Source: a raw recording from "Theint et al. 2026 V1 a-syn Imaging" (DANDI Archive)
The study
Thy1-jRGECO1a mice received an injection into primary visual cortex (V1) of either alpha-synuclein pre-formed fibrils, which seed aggregates like those in Lewy body dementias, or a control solution. They were imaged through a cranial window over the following months to ask how the pathology affects spontaneous and visually evoked neuronal activity.

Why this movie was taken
It is one of many recordings, not chosen for what it shows, so it may be uneventful. The awake, head-fixed mouse views drifting gratings 1 month after injection; whether it got fibrils or control is not given. Two-photon imaging in upper-layer V1 shows jRGECO1a, a red calcium indicator that brightens in neurons and their processes when they fire; it does not report aggregates. Left: fluorescence. Right: rise above baseline (dF/F against each pixel's 30th percentile, 0 to +85%), smoothed; faint flickering grain is photon noise. By protocol, gratings in one of 8 directions appear for 1 s with 3 s of gray between; onsets and directions are not in the file. The 59.6 s excerpt has 150 frames, 0.4 s apart, each averaging 4 raw frames at 10 Hz. Pixels are 1.1 µm. Frames were rigidly aligned; depth motion remains, bleaching is uncorrected, and the view may be rotated or mirrored.

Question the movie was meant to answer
Which neurons or processes change in fluorescence while gratings are shown, when, and how strongly?

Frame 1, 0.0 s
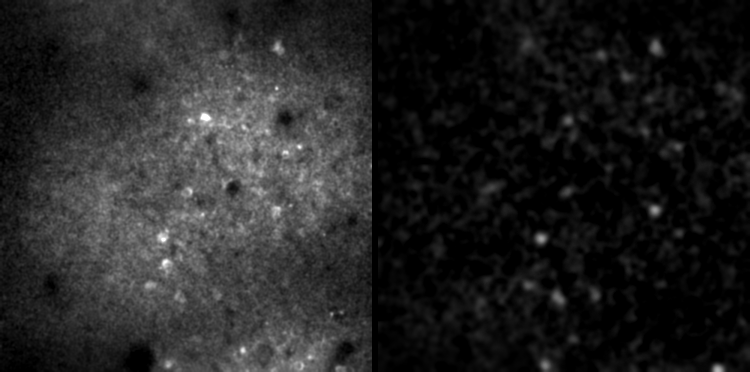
Upper-layer V1 holds excitatory pyramidal neurons embedded in neuropil, a felt of dendrites and axons, and supplied by vessels, probably the dark round or patchy gaps here. Spikes open voltage-gated calcium channels, and jRGECO1a reports the calcium that enters, rising quickly and decaying over hundreds of milliseconds, so a 0.4 s frame sums recent firing rather than resolving spikes. In mouse V1 generally, many such neurons prefer particular grating directions, so each stimulus should recruit a sparse, changing subset, on top of activity driven by arousal and running. Seeded alpha-synuclein could alter that balance, but this mouse's treatment is unknown.

At the start the network is sparsely active. About ten scattered spots, mostly matching cell bodies, sit modestly above baseline, while the neuropil between them is near its own, which argues against a broad synchronous event. Resting brightness does not predict activity: the brightest object in the upper-centre field shows little rise, and of two adjacent bright somata lower down, one is elevated and the other is not. Some small, intense puncta may be indicator accumulated in lysosomes, known for jRGECO1a. Whether these cells are responding to a grating or firing spontaneously cannot be told from one frame, and early, unbleached signal may add slightly to the rises.

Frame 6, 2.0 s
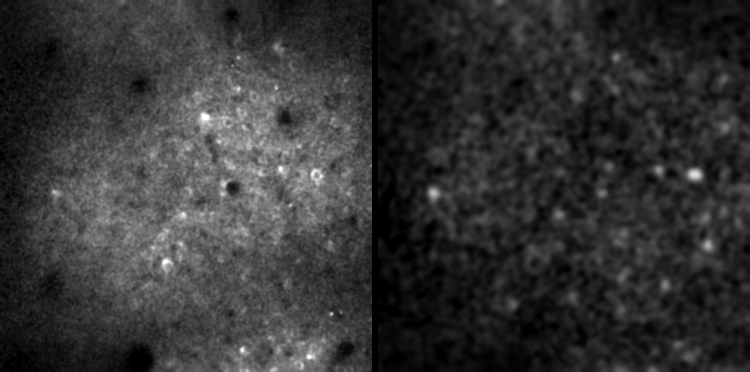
Activity passes from one small group of neurons to another rather than building up in a fixed set. At 0.4 s a soma left of centre and one near the top flare, then fall steeply by 0.8 s, consistent with brief bursts followed by calcium clearance. At 0.8 s the upper of the two adjacent somata peaks with a close neighbour and a cell to the lower right, and these fade by 1.6 s. The lower soma stays bright but shows little rise, which again separates resting brightness from firing.

As the somata quieten, the neuropil rises weakly, first on the left at 1.2 s and across most of the field by 2.0 s. This probably reflects shared input or arousal in many axons and dendrites, though a slight depth shift could contribute. At 2.0 s a new group lights up, led by a ring-shaped soma on the right, its indicator excluded from the nucleus. A grating could have recruited it, but a single episode cannot show that.

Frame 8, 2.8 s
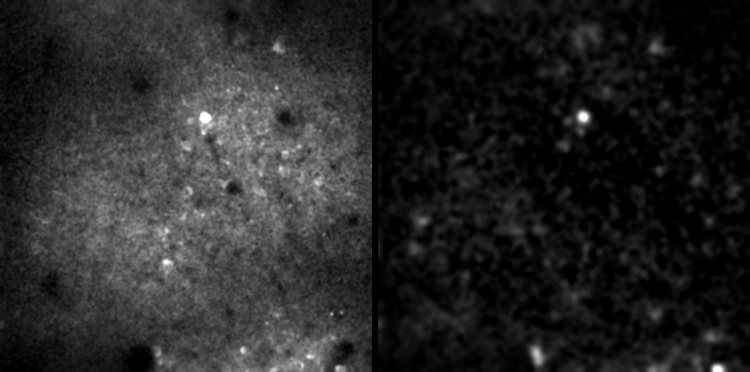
The active group changes again: the neuropil rise has collapsed, while a few neurons fire strongly on their own. The ring-shaped soma on the right loses nearly all its signal by 2.4 s, and the neuropil sinks through 2.8 s, so the shared input or arousal behind that rise was probably brief. Half-decay times of 110-180 ms were measured in visual cortex of Thy1-jRGECO1a mice (PMC6181368), so calcium clearance alone can explain such a loss within 0.4 s.

The brightest upper-centre object brightens at 2.4 s and further at 2.8 s, suggesting sustained firing. It was quiet at the start but is not inert, so it is probably a neuron with high resting fluorescence. A neighbouring soma peaks at 2.4 s and fades by 2.8 s, so adjacent cells differ in duration. A cell near the top also rises at 2.4 s and then weakens. Structures at the lower edge rise too, though motion makes edge signals less certain. Whether a grating drove this remains open.

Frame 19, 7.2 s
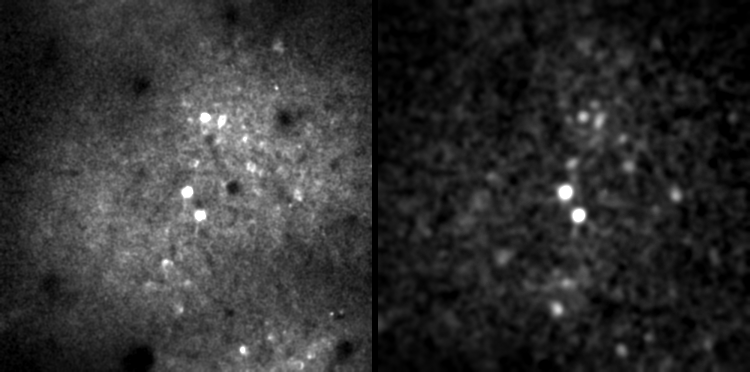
The network falls into a lull, then recruits a local group of neurons almost together. The upper-centre cell stays near its peak through 3.2 s and still holds about half its rise at 4.0 s, longer than the indicator needs to clear, so it fired for more than a second. It flares again at 6.8 s, when the neuropil around it is at its lowest so far. Other transients are brief and scattered, including the top neuron at 5.2 s and a spot beside the central vessel-like gap at 6.0 s.

A ring-shaped soma left of that gap rises at 3.2 s, again from 4.8 s with a peak at 5.6 s, and is quiet at 6.4 s. At 7.2 s it flares to the top of the display range, together with a neighbour just below that had only begun to rise at 6.8 s. Smaller rises appear in several cells above, to the right and below as the neuropil rebounds. Shared input, perhaps a grating, could synchronise these cells. The ring soma's 3.2 and 7.2 s rises are one 4 s grating cycle apart, but its 5.6 s peak is not. Saturation of the display hides the true size of the response.

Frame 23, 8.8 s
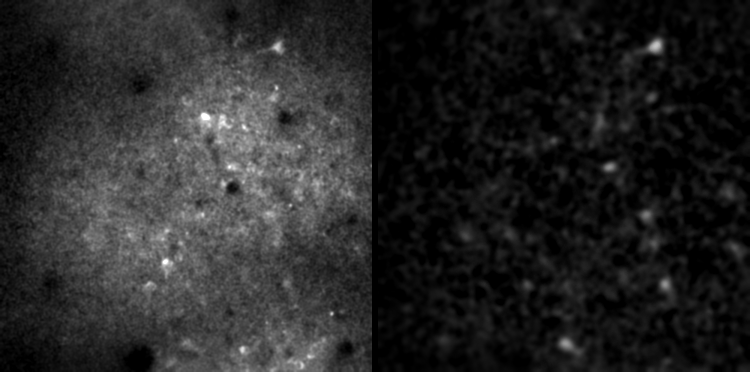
The co-active pair keeps firing for a frame longer, then falls silent as activity passes to other neurons, so its shared drive was brief. Both cells are still near the top of the display range at 7.6 s. The upper cell then roughly halves with each frame and is at baseline by 8.8 s. The lower cell runs about one frame behind, perhaps because it fired longer or held more calcium.

As the pair fades, the neuropil reaches its highest level so far at 8.0 s, with scattered cells on the left and a strong right-hand soma. The upper-centre cell's elongated neighbour, raised since 7.2 s, flares at 8.4 s. Most of this is gone at 8.8 s, when a neuron near the top lights up with a tapering process, probably a dendrite. This line's jRGECO1a clears fast enough for such a drop (half-decay 110-180 ms, PMC6181368), so the change may simply be a handover of firing, though a focus shift is not excluded. The neuropil rises at 2.0 and 8.0 s lie 6 s apart, so they cannot be the same point of a 4 s grating cycle, but they could be two different points of it, such as onset and offset.

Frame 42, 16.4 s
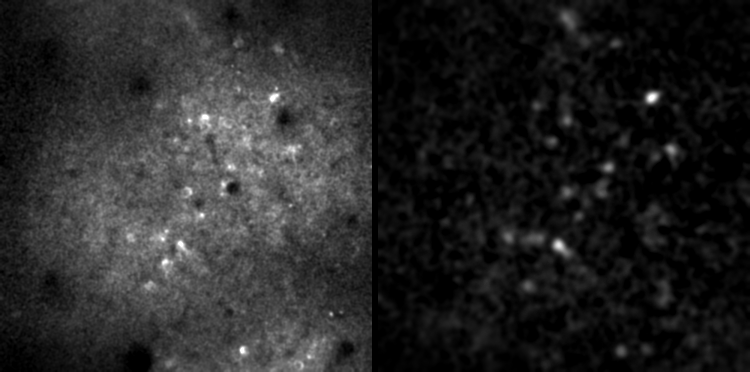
The network keeps rotating through small groups of neurons, but some cells now fire repeatedly. The top neuron's burst is over by 10.0 s, apart from a weaker rise near 15.2 s. The upper-centre cell rises at 10.8 s with a soma below it and one to the right, and at 11.2 s the ring-shaped soma left of the central gap joins them. The ring soma rises again at 12.4 s and faintly at 15.2 s. Its rises at 3.2, 7.2, 11.2 and 15.2 s follow the 4 s grating cycle, although those at 5.6 and 12.4 s do not. The soma below the upper-right gap shows a second timing, rising at 2.0, 6.0 and 10.0 s.

The broadest recruitment runs from 12.4 to 13.2 s: the neuropil rises while a soma beside the upper-right gap and a right-hand soma stay strong for three frames, with an elongated structure near the top, perhaps a dendrite. Shared input or arousal could explain this. By 14.0 s different cells lead, the small soma below the upper-centre cell flares at 14.4 s, and 15.2 s is quiet. The soma beside the gap flares again at 16.0-16.4 s, with a neuron near the persistently bright lower soma at 16.4 s. Repeats at one grating interval favour visual drive without proving it.

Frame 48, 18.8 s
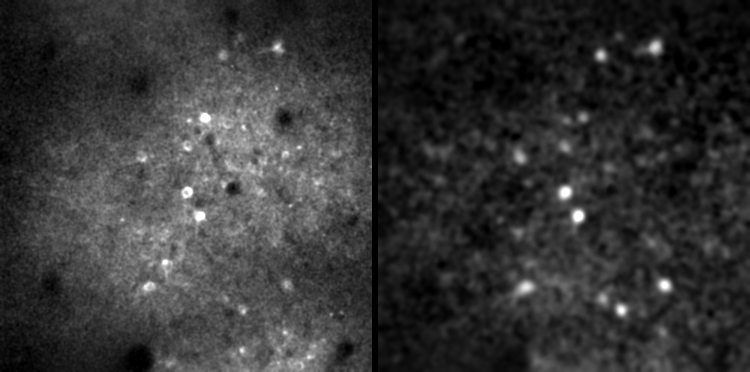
The network falls almost silent, then recruits a scattered ensemble within one frame. The active cells fade through 17.2 s, and almost none remain above baseline at 17.6 s. At 18.0 s a few somata beside and to the right of the central vessel-like gap rise with one near the lower edge. Among them is the soma below the upper-right gap, whose rises at 2.0, 6.0, 10.0 and now 18.0 s all fall on one 4 s grid. By 18.4 s only the soma just above the central gap stays strong, and it has roughly halved by 18.8 s.

The ring-shaped soma and its lower neighbour then flare together, as at 7.2 s, with neurons near the top and across the lower field and one of the larger neuropil rises so far. The pair's return makes shared drive more likely than coincidence, and the ring soma's activity at 7.2, 11.2, 15.2 (faint) and now 18.8 s nearly fits the grating cycle. Visual drive is therefore more plausible for both timings, with direction preference perhaps explaining the uneven amplitudes and missed cycles.

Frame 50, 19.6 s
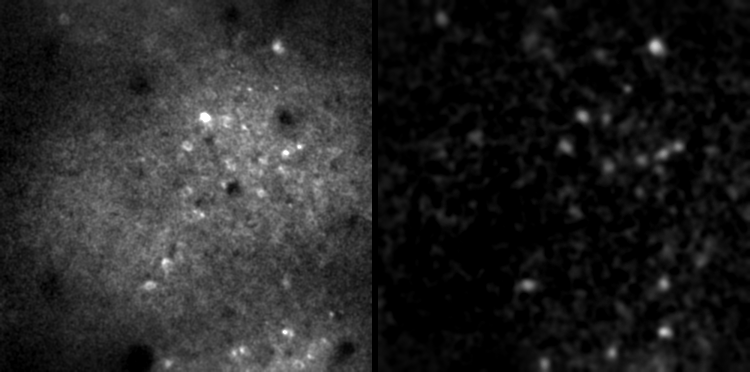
The ensemble breaks up within 0.8 s, but its neurons do not quieten together, so they probably shared a trigger without firing for equally long. The ring-shaped soma and its lower neighbour fall by 19.2 s and are near baseline at 19.6 s, with the lower cell again slightly behind, as after 7.2 s. The cell below-left of the persistently bright lower soma instead peaks at 19.2 s, near the top of the display range, while a lower-right soma stays strong; both then weaken. The bright lower soma itself hardly changes, so its resting brightness still does not reflect firing.

The top neuron remains elevated as its tapering process disappears. Meanwhile a short row of small spots, perhaps one dendrite or several neighbouring processes, rises modestly between the central and upper-right gaps. Neuropil across the left and centre drops at 19.6 s, as would follow the end of a shared input. The group's brevity is compatible with a grating response, but does not establish one.

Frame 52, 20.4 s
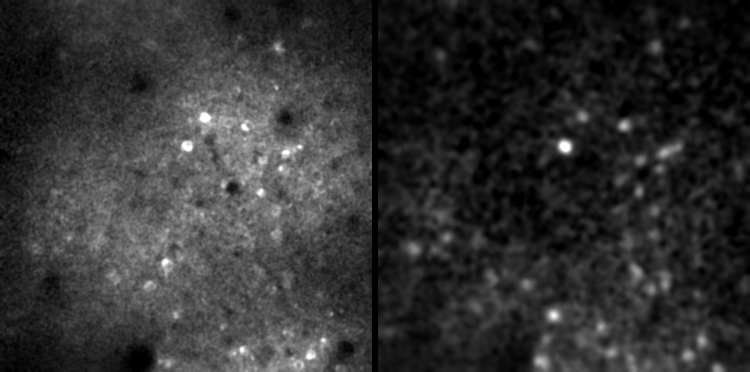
Activity passes to a neuron that fires strongly for longer than a single frame, while the previous ensemble finishes fading. The small soma just below the upper-centre cell, moderately raised in the 18.8 s ensemble and weaker since, flares at 20.0 s and stays near the top of the display range at 20.4 s. That persistence suggests continued firing, since one brief burst would already be decaying. It had flared in the same way at 14.4 s. A soma above the row of spots and another below the two adjacent bright somata also rise, as the top neuron and the cell below-left of that pair quieten.

The row of spots stays elevated and partly merges into a streak, which could be one dendrite or neighbouring processes blurred together by smoothing. The neuropil rises broadly at 20.0 s, then falls around the centre while strengthening below and to the left, suggesting that different patches receive input at different times. The flare follows the 18.8 s ensemble by 1.2 s, so a shared response to grating onset is less likely, though a delayed or offset response remains possible.

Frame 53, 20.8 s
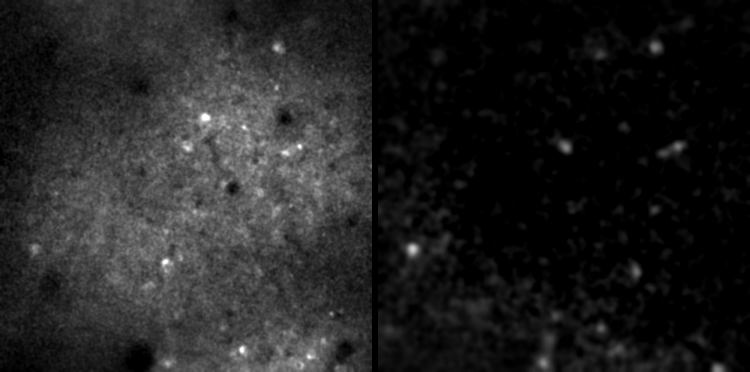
The active neurons quieten together, probably because shared drive ended and calcium cleared. Within 0.4 s the small soma below the upper-centre cell falls from near the top of the display range to a modest remnant, the soma below the two adjacent bright cells nearly disappears, and neuropil over the centre and right drops to baseline or below, the steepest field-wide fall so far. jRGECO1a in this mouse line has half-decays of 110-180 ms (PMC6181368), so one frame is long enough. The central gap, the vessel-like strip and the smallest puncta keep their contrast, so a focus shift is not needed, though a small one cannot be excluded.

Against this drop, a soma at the far left strengthens, so not every cell lost its drive. The top neuron holds its modest rise. The streak near the upper-right gap weakens, and two separate puncta underlie it in raw fluorescence, so it may not be a single dendrite.

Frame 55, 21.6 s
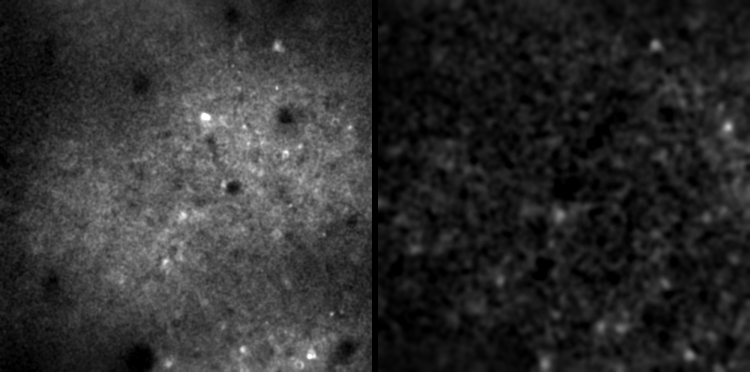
The network returns to weak, scattered activity, with no strong ensemble replacing the one that faded. The neuropil over the centre and right recovers by 21.2 s and is faintly raised across most of the field at 21.6 s, so broad input returned within a second of its collapse. The far-left soma loses most of its rise within 0.4 s, a decay this fast indicator can follow once firing stops.

The small soma below the upper-centre cell fades to near baseline. The two puncta under the former streak separate and weaken, so a single dendrite remains unproven. At 21.2 s the upper-centre cell and two cells to the right of the central gap rise modestly, then subside as a far-right soma and one below-left of that gap appear. The top neuron stays weakly elevated.

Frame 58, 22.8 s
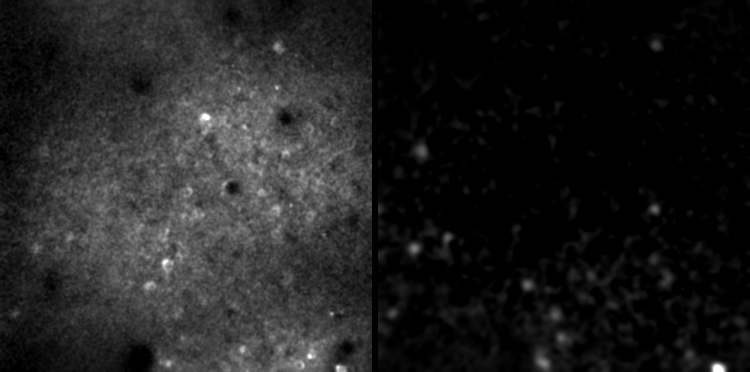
The network briefly recruits a scattered group at 22.0 s, then most of its signal disappears within 0.8 s as firing stops and calcium clears. The top neuron strengthens with a lower-right soma as neuropil rises broadly, compatible with shared input or arousal. The lower-right soma stays strong at 22.4 s, as continued firing would allow, but is gone at 22.8 s. Two spots between the central and upper-right gaps light up at 22.0 s and are weak by 22.4 s, a very brief burst by this indicator's standards.

Two left-hand somata peak at 22.4 s and weaken. One is the far-left soma that rose at 20.8 s; it is already fading at 22.8 s, while neuropil over the upper and central field falls to baseline or below. A lower-right corner cell brightens strongly, though edge motion makes firing uncertain. The ring soma left of the central gap shows no clear rise 4 s after its last flare. If gratings drive it, it must skip some, as a direction-selective cell would.

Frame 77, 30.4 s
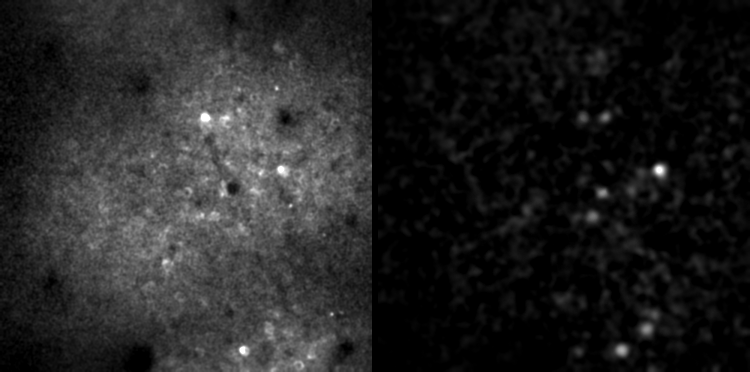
The network stays sparse, handing activity from isolated neurons to a loose ensemble around the central gap. A far-left soma, close to but distinct from the one raised at 22.8 s, stays strong from 23.6 to 24.0 s. A soma right of the two adjacent bright cells then fires from 24.4 to 25.2 s, joined at 24.4 s by the small soma below the upper-centre cell and the soma below the upper-right gap, and at 25.2 s by the upper-centre cell. All are largely gone by 26.4 s, and a lower-edge cell fires almost alone at 27.2 s, with neuropil at its lowest so far.

At 27.6-28.4 s the ring-shaped soma, briefly its lower neighbour, several right-hand somata and lower cells rise modestly with left-sided neuropil, suggesting shared input. The upper-centre cell and top neuron fire at 28.8 s and the ring soma again at 29.2 s. The soma below the upper-right gap then flares at 30.0-30.4 s. Its rises at 2.0, 6.0, 10.0, 18.0 and 30.0 s all fall on one 4 s grid, which favours visual drive, although its 24.4 s flare is off that grid. The lower-edge cells' return suits spontaneous or arousal-linked firing better.

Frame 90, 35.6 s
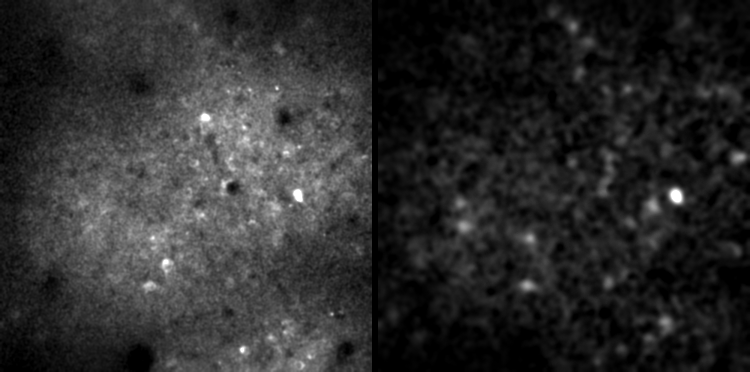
The network keeps handing activity between small groups. The soma below the upper-right gap is quiet by 31.2 s. At 32.0 s a cell below-left of the persistently bright lower soma rises with a stronger one to its right; both weaken but remain visible at 32.8 s, longer than one brief burst would last, so they probably kept firing. Two spots beside the central gap then flare at 34.0 s and are weak a frame later.

The upper-centre cell rises at 30.8-31.2 s and again at 34.8-35.2 s, about one grating cycle apart, both times as neuropil is low. The vessel-like strip beside it is no darker than usual, so these rises look like real firing against a quiet network rather than a change of focus.

At 35.6 s neuropil recovers widely as a right-hand soma flares to the top of the range, probably from strong firing. The below-left cell rises again after 3.6 s. With earlier rises near 16.0, 19.2 and 27.6 s, it is returning at close to whole 4 s cycles, which makes visual drive more plausible.

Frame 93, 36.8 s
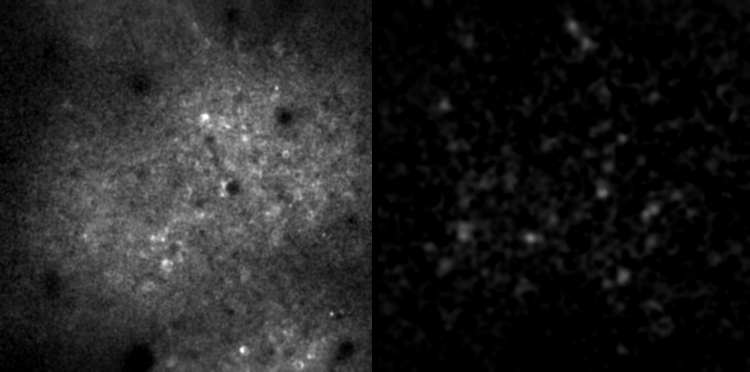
The network moves quickly from one strongly active neuron to the ring-shaped soma and its lower neighbour, then quietens broadly. The right-hand soma falls steeply by 36.0 s but keeps a moderate rise through 36.4 s, suggesting a burst followed by weaker firing, while the neuron beside it climbs more gradually and peaks at 36.4 s.

The pair flares together at 36.0 s, 8 s after their previous shared activity. Their repeated coupling supports shared drive, and two grating cycles would fit that interval, but the flare comes about 0.8 s later in a 4 s cycle than the early ones, so visual drive remains unproven for this event. This time the two cells decay in parallel, so the lower cell's lag in its earlier flares is not a fixed property.

At 36.4 s a soma below-left of the upper-right gap and a spot beside the central gap rise. Nearly everything weakens by 36.8 s as neuropil drops widely, as expected when a shared input ends.

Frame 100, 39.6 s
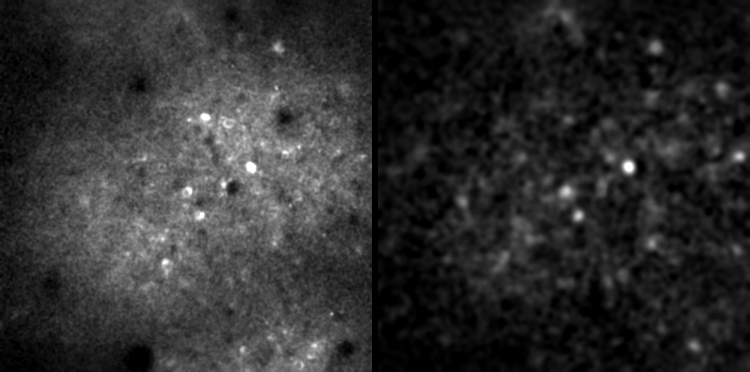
The network alternates between near-silence and brief ensembles, ending with a strong one recruited over about 0.8 s. A faint neuropil rise at 37.2 s fades, and at 38.0 s the soma below the upper-right gap fires with two cells beside the central gap. That is 20 s after the 18.0 s episode, again a whole number of grating cycles. Both cells and neuropil sit low at 38.4 s. At 38.8 s the upper-centre cell flares, the ring-shaped soma rises strongly with a cell to its left, and a lower-right corner cell brightens. By 39.2 s the ring soma peaks and its lower neighbour and a soma above-right of the central gap join at full strength.

The pair peaks as neuropil recovers, which supports real firing from shared drive. It returns only 3.2 s after its last flare, too soon for a constant latency to 4 s gratings, although 39.2 s does match the timing of its early flares.

At 39.6 s the pair decays together while the soma near the gap stays bright, probably still firing, amid raised neuropil.

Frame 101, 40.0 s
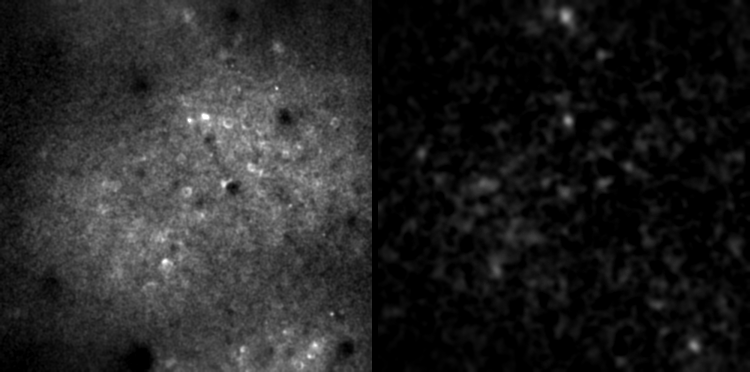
The ensemble collapses within 0.4 s as its drive ends and calcium clears. The soma above-right of the central gap falls from the top of the display range to a faint remnant, while the ring-shaped soma keeps only a weak rise and its lower neighbour is near baseline. Neuropil drops over most of the field at the same time. With half-decays of 110-180 ms in this mouse line (PMC6181368), such a fall needs no movement of the tissue, and the small punctum beside the upper-right gap and the central gap itself stay sharp.

Against the drop, a small cell just left of the upper-centre cell brightens. The top neuron loses its rise, and a separate compact structure further along the upper edge, perhaps the body or process of another cell, lights up instead. The lower-right corner cell stays raised, suggesting continued firing. None of this by itself assigns the ensemble to a grating.

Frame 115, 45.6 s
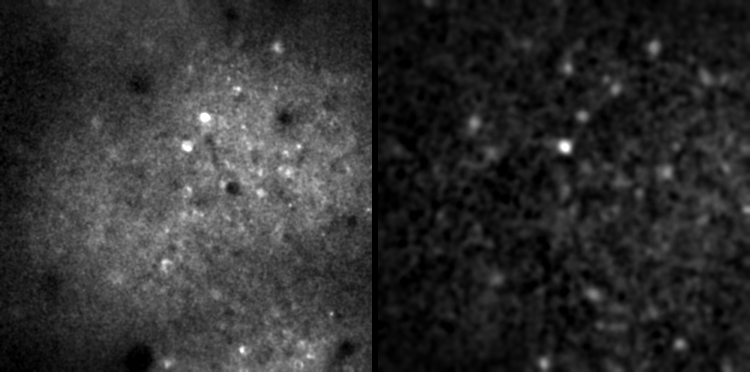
The network quietens, then passes activity among several neurons before a broad, weak rise. By 40.8 s the lower-right corner cell is faint. The upper-centre cell flares alone at 41.2 s over low neuropil. The soma below the upper-right gap flares at 42.0 s, one grating cycle after its 38.0 s firing, and is mostly gone by 42.4 s. The upper-centre cell flares again at 42.8 s with a small soma below-right of it and two lower cells, and the cell below-left of the lower bright soma follows at 43.6 s.

The upper-centre cell drops, then stays at the top of the display range from 44.4 to 45.2 s, so it fires for about a second. Flares at 41.2, 42.8 and 44.4 s are too frequent for grating onsets alone. The top neuron builds from 42.8 s and stays strong through 45.2 s, peaking at 44.4 s with a neighbour, which suggests sustained firing.

At 45.6 s the small soma below the upper-centre cell, last strong at 24.4 s, flares as neuropil rises, especially on the right, consistent with shared input or arousal. The ring-shaped pair shows no clear flare.

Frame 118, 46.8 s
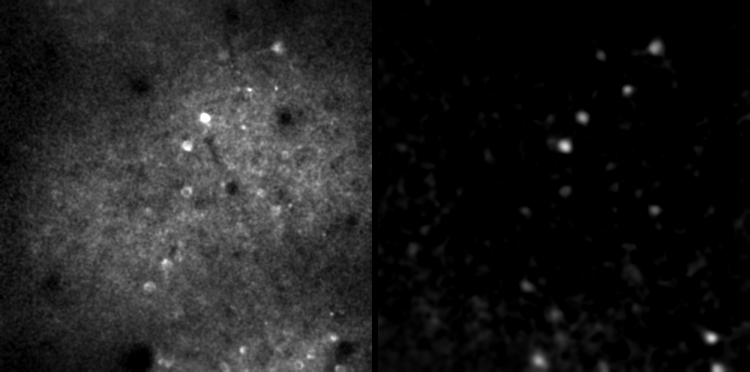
One neuron keeps firing while its partners drop out, and then the surrounding network falls quiet. The small soma between the upper-centre cell and the ring-shaped one, which flared for two frames at 20.0 s, now stays near the top of the display range through 46.4 s and is still strong at 46.8 s. Because its rise outlasts the fall of the neuropil around it and this indicator clears quickly, it probably reflects continued spiking for over a second. A 1 s grating could produce that duration, but so could a spontaneous burst.

A left-hand soma and one just above the central gap flare at 46.0 s and are weak by 46.4 s, brief bursts followed by clearance. The neuropil falls first in the upper field, then nearly everywhere by 46.8 s, as it did at 22.8 s, six whole grating cycles earlier. Against that background the top neuron brightens with its process, the ring soma rises faintly and lower-edge cells brighten. A focus shift could contribute to these, particularly at the edge, but nothing in the fixed structures requires one.

